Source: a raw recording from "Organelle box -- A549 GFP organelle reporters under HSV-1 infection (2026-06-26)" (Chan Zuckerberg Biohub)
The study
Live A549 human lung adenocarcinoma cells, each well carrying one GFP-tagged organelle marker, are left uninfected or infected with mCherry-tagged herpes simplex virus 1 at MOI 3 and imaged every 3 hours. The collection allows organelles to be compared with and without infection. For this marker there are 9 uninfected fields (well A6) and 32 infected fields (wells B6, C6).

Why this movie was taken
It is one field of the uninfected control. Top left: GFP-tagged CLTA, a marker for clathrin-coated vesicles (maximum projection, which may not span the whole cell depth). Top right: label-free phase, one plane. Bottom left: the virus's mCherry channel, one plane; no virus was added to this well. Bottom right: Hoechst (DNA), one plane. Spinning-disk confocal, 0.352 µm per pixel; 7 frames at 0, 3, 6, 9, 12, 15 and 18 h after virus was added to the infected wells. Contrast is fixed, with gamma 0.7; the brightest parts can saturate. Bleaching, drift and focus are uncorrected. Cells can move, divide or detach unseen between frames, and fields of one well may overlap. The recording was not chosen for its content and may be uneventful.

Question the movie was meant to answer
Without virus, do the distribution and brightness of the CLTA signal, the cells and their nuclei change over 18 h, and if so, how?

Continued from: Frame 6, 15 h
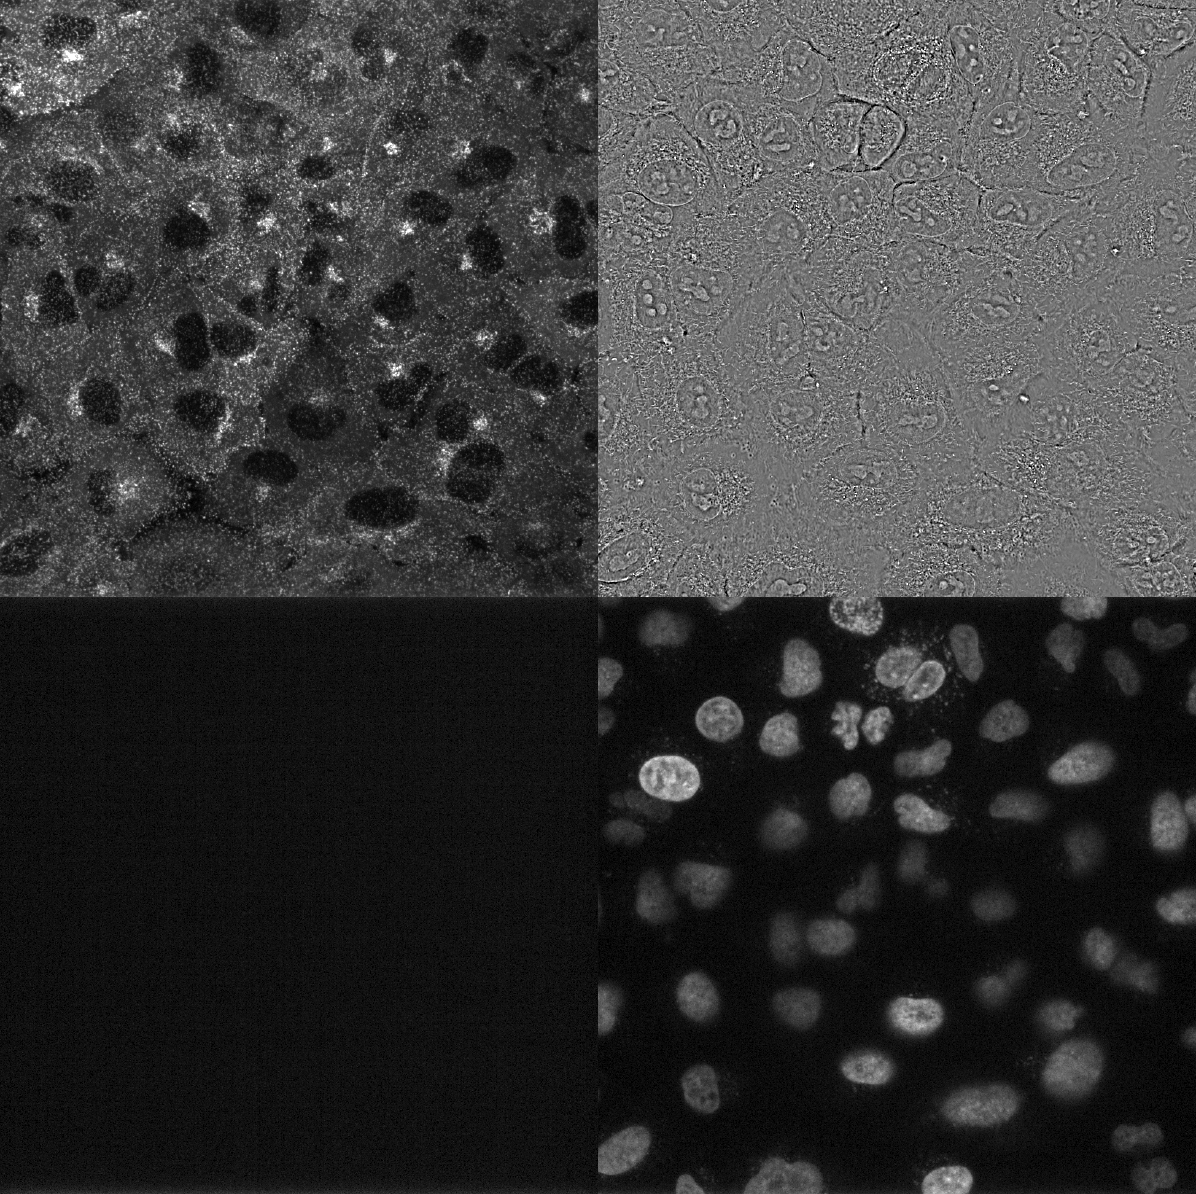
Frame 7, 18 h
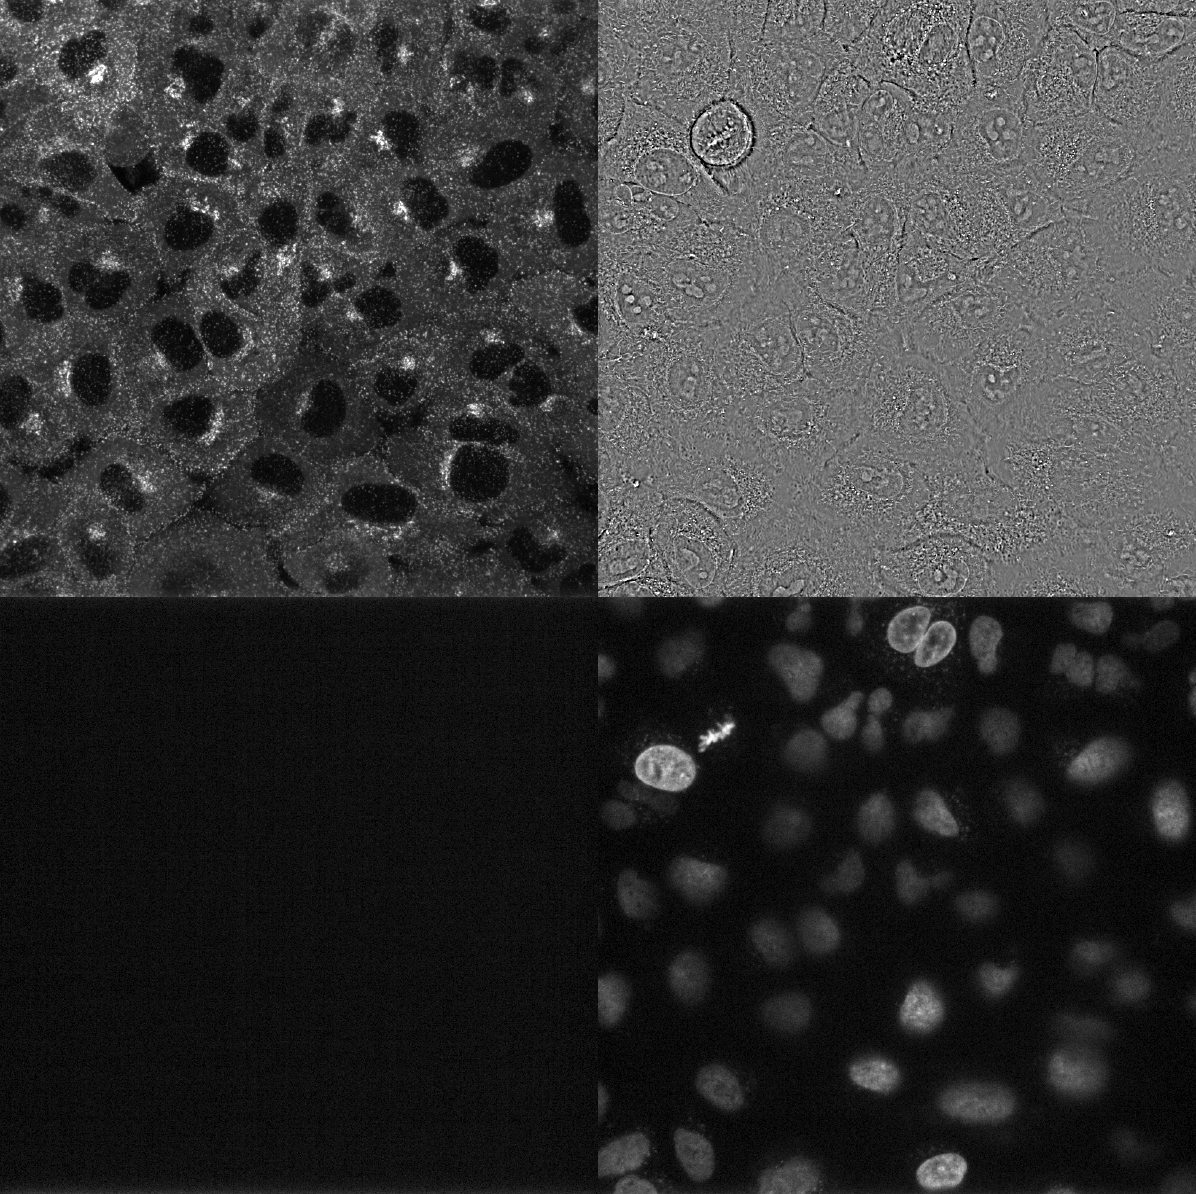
The sheet is still proliferating at the end of the control. In the upper left, the round interphase nucleus of 15 h has become an edge-on metaphase plate in a rounded, phase-bright cell. Its CLTA is a faint haze without an evident cluster, and a dark gap beside it suggests substrate vacated by rounding.

The presumed 15 h daughters now have dimmer, decondensed, smoother nuclei, supporting G1 entry, though one is constricted into two lobes. At the top edge, the granular nucleus has given way to two small, dim ones, probably daughters, consistent with prophase at 15 h. The tightly paired nuclei have moved together, again favouring one binucleate cell.

Most interphase cells keep juxtanuclear CLTA clusters and puncta, and nuclear shadows are crisp again although the sheet is no less crowded. Over 18 h, mitosis and migration rearrange CLTA locally, while puncta density stays at about 8 per 100 µm² and clusters keep their contrast with the cytoplasm. Perinuclear cytoplasmic CLTA ends about 20% higher than at 0 h. Thicker, more crowded cells or out-of-focus light could explain that modest rise without more clathrin being made. mCherry stays empty.

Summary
CLTA marks clathrin in coated pits, endosomes and the trans-Golgi network, plus a soluble pool. At 0 h most A549 cells held a juxtanuclear CLTA cluster, scattered puncta and cytoplasmic haze, in a patchy sheet with about a third of the field uncovered. Cells then migrated, spread and divided. Uncovered area fell to about 10% by 6 h and 6% by 9 h, even though a cell rounding for mitosis reopened the gap locally at 9 h; narrow slits remained at 12 h and almost none at 15 h. Nuclei in the field roughly doubled, from just under 30 to more than 50, with division clearly contributing and immigration possibly adding.

Mitotic cells at 6, 9 and 18 h lost the compact cluster and nuclear shadow, leaving mainly haze, with puncta remaining in the 6 h teardrop cell. In other mammalian cells the Golgi disperses by metaphase and reassembles from telophase (PMC4679863), which probably explains this. Presumed daughters at 3 and 15 h still lacked strong clusters. Cells where the 9 h mitoses had stood carried clusters by 12 h, so recovery probably takes no more than 3 h.

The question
Largely answered for this field. Without virus, the CLTA pattern persists in interphase cells: puncta density stays near 8 per 100 µm² and clusters keep a similar contrast with the cytoplasm. Individual cells lose clusters in mitosis (6, 9, 18 h), and the CLTA signal covers more of the field as cells fill it. Perinuclear cytoplasmic CLTA rises by about 20% from 0 to 18 h, and by roughly 10–40% in three other uninfected fields of this well. Thicker, crowded cells or out-of-focus light are likelier than new expression but are not separated here. The softer nuclear shadows at 15 h were reversed at 18 h and probably reflect focus. Nuclei become more numerous and somewhat smaller (median about 200 to 170 µm²); lobed nuclei increase in number but not clearly as a share in this field. mCherry stays empty. Lineages across 3 h gaps are inferred, and fields of one well are not independent replicates.

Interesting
First, CLTA appears to mark the spindle. A patch about twice as bright as nearby cytoplasm lies inside the 6 h chromosome ring, and two patches flank the chromosomes of a rounded cell at 9 h. Clathrin on kinetochore fibres, which it stabilises in other cells (PMC13400153), predicts both views; Golgi remnants near the poles or uneven cell thickness could mimic them. Confidence is moderate; a tubulin co-label with optical sections would test it. Whether clathrin is needed there is a separate question, since one chicken B-cell study found it not essential for mitosis (PMC2518958).

Second, a chromatin bridge appears at 6 h, and lobed or constricted nuclei are seen at 15 and 18 h. These could reflect chromosomal instability, normal early G1 shape, crowding, or damage from Hoechst and repeated illumination. I am confident of the bridge and shapes, not of a link between them. Lineage tracking every few minutes, γH2AX staining and a dye-free or low-light control would separate these.

Third, fine Hoechst granules surround the persistent paired nuclei (0 to 18 h) and some other nuclei. They could be mitochondrial DNA, dye in lysosomes, micronuclear fragments or mycoplasma. The granules are clear, their identity unknown; mitochondrial and lysosomal markers, anti-DNA staining and mycoplasma PCR would test it.

